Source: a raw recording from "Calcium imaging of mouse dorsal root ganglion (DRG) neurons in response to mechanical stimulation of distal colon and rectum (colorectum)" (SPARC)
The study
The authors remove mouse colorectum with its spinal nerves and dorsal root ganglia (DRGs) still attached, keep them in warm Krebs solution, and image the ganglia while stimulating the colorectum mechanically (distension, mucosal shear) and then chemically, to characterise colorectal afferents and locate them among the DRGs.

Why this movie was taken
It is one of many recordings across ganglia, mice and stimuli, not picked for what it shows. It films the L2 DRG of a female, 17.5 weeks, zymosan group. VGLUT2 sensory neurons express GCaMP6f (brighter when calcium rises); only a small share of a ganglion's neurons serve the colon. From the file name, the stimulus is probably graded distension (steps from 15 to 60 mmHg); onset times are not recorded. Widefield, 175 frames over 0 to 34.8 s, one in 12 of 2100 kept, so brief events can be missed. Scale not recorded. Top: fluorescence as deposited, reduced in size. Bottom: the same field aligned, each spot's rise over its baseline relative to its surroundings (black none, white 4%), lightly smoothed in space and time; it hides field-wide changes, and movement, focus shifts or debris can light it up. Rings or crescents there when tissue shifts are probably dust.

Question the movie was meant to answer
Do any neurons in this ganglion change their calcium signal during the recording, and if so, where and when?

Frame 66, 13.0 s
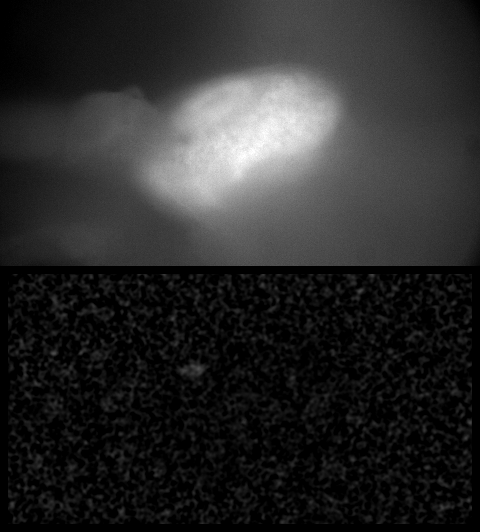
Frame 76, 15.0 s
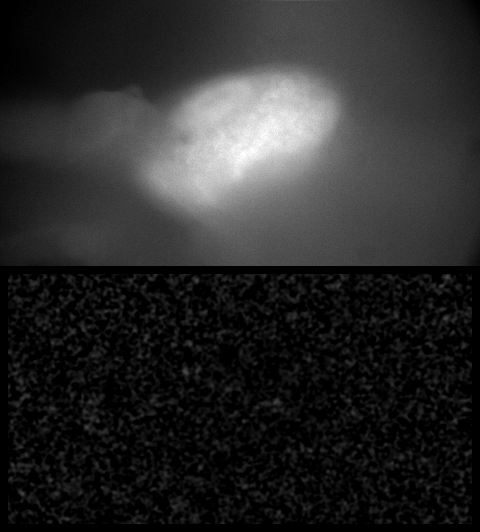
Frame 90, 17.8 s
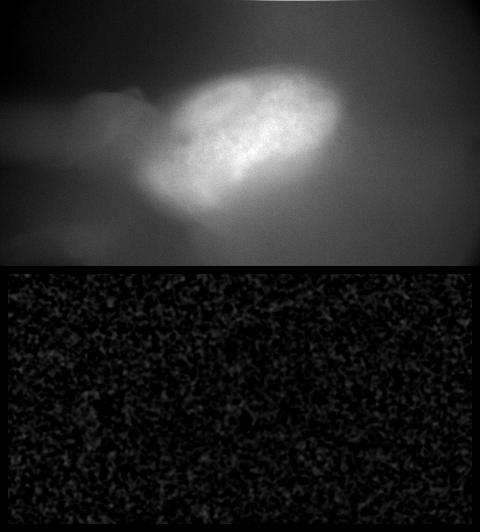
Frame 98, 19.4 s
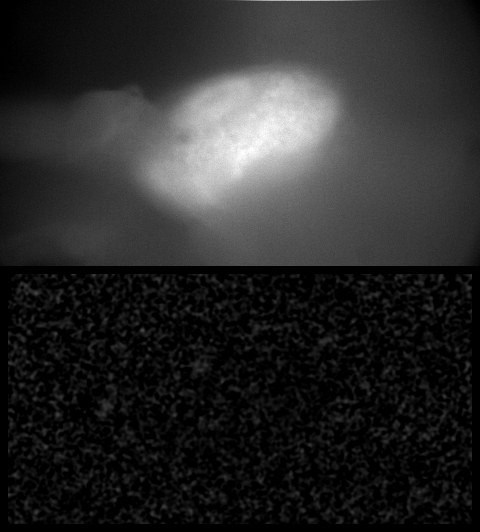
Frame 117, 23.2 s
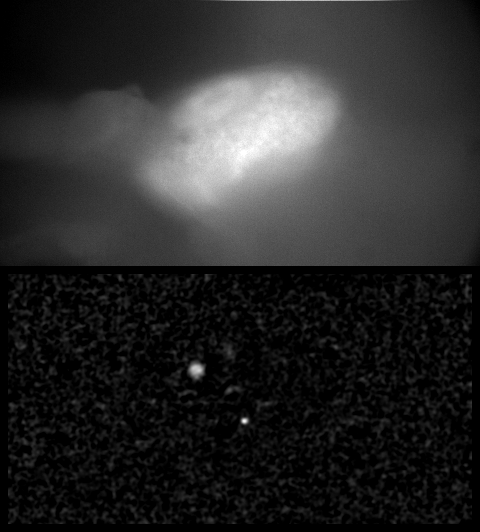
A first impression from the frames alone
The upper neuron's site brightens after each of the four probable pressure releases: a possible off-response. The notes treat this cell as unrelated to the steps. Lined up against the ganglion's slides back to rest (about 11, 17.6, 24 and 30.7 s), its site rises at about 12.4, 18.4, 24.8 and 31.8 s, roughly 1 s after each release. The third rise is a strong burst; the others are weak, and the one at 18.4 s barely exceeds background. The rest position alone does not explain this, because the wide patch is absent at rest during 0 to 6 s and each rise starts after most of the return. A delayed off-response, or a reaction to refilling, flow or recoil when the wall relaxes, would be unusual for a distension afferent. The cell also rises inside holds (22.2 to 23.4 s, and weakly near 27.4 and 29.6 s), so it is not purely off-driven, and four events could be coincidence.

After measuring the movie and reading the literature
Neuron flickers, but not clearly at pressure release
One sensory neuron in a mouse ganglion brightened in or just after each of four short rests between probable bowel-pressure steps, but it was brightest during a step, and the timing does not show that release triggers it.

The tests that matter most come first. Alignment to valve times at 60 Hz, and repeats with varied pauses, cannot be run here. The size of the rise after release does not beat circular shifts (p 0.26 to 0.46 in three versions), and the same soma shows no event after 0 of 4 releases in a second distension run, in a less sharp plane.

What is seen is real activity in one neuron. One compact soma in an L2 ganglion brightens at about 13, 18.8, 25.6 and 32.4 s, by 0.8 to 2.5% in the windows used, after 4 of 4 probable releases. None of 735 overlapping sites reaches those values. The maps match the cell's strong burst at r = 0.72 to 0.95, against 0.14 and 0.17 for quiet comparisons, and shifted or blurred baseline images do not mimic it. The events survive without the matched filter and in odd and even frames separately. Neither averaging nor excerpting made them, though keeping 1 frame in 12 blurs their timing.

Release as the cause is untested and weakly supported. Only 4 of 7 events are post-release. A peak falls 0.6 to 2.0 s after 4 of 4 releases with light smoothing (p 0.002 to 0.01), but 2 or 3 of 4 with heavier smoothing, and 1 of 4 within 1.4 s; the window was chosen with the data in view. Rests last only about 1.5 s, so the same peaks also sit near 3 of 4 step onsets. The first peaks 0.1 s after step 2 begins, and the largest burst lies inside hold 3. The best point for an off-response is the event at 32 s, which no step follows.

My reading is irregular bursting during this run, with 78% of the signal after 19.4 s; that it was driven by distension is inference. Quiet for about the first 8 s and silence in three other movies fit that, but do not prove it, and no retrograde label shows that the cell serves the colorectum. A true unloading, recoil or contraction signal stays possible at about one in five; the bath recipe lists no muscle blocker. Another mouse's L6 cell fires near some step edges and at other times, so it is not a repeat.

The nearest paper opened, PMC7991386, uses the same preparation and classes cells by pressure and shear, with no off class in the passages read. Four other papers, read by keyword, gave no deflation-locked colorectal response. That absence is weak evidence. If anything is new, it is one cell's post-release events, cause unknown.

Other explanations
1. Delayed off-response, or firing from recoil, refilling or contraction after release: 20% (lowered after the onset test). For: a rise after 4 of 4 releases; the fourth is followed by no later step. The Krebs recipe lists no smooth-muscle blocker. Against: tests (c) and (d) above; 3 of 4 step onsets fit as well; strongest event in a hold; no event in same-plane shear.
2. High-threshold distension afferent with slow recruitment and afterdischarge: 15%. For: 78% of signal in the second half. Against: events at 13 and 18.8 s, falling activity in hold 4, no step shape.
3. Spontaneous firing unrelated to distension: cannot be separated from the best explanation. Against: quiet for about the first 8 s and in three other movies.
4. Motion, focus or dust artefact: 5%. Against: footprint match, null sites, synthetic shift and blur. Real focus change was only imitated by blur.
5. Bleed from the neighbour at x185, y105: under 3%. It dims and stays low.

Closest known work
Nearest: PMC7991386 (opened, passages read): same preparation, indicator and 15-60 mmHg, 5-s steps; no release response in what I read. What would be left as new is only a post-release event in one L2 soma, with cause untested.
PMC6513768 (opened, keyword passages): same group, 791 lumbosacral colorectal afferents; no match for off-response, spontaneous, deflation, termination, removal, tonic or phasic. Differs: no L2.
PMC10501318 (opened, keyword passages): sacral DRG calcium imaging with colon brush insertion and extraction and balloon inflation; extraction responses are included but involve rubbing; no deflation response in the passages read.
PMC3791392 (opened, keyword passages): calcium in colonic afferent endings during stretch with muscle paralysed; no release response in the passages read.
PMC13254814 (opened, keyword passages): bladder afferents, drained after filling; no off-response in the passages read.
Established knowledge, not tested here: on/off discharge is ordinary for rapidly adapting mechanoreceptors.

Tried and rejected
- Dust, misregistration or simple blur: rejected by synthetic tests and footprint match.
- Rest position brightening the site: rejected.
- Two cells behind the wide patch near 13 s: the registered raw map is centred on the same soma.
- Fixed contrast at 0.8-1.6 s after minus before release: +0.08, +0.73, -0.74, -0.38%, so 1 of 4 passes.
- Rise at 0.6-2.0 s over the level at release: 0.72, 0.70, 0.01, 0.35%, so 2 of 4 exceed 0.5%.
- My first jitter statistic on size gave p = 0.25.
- Averaging or excerpting: the events persist in odd and even frames and without the matched filter. But 1 in 12 frames is kept, so single spikes and exact onsets are lost, and smoothing changes the count of hits from 4 to 2 of 4. Widefield could also merge cells stacked in depth.
- Edge cell in L6 20200616: 8 transients at mixed times, not a repeat. Step edges derived there from slow cells were too noisy for a formal test.

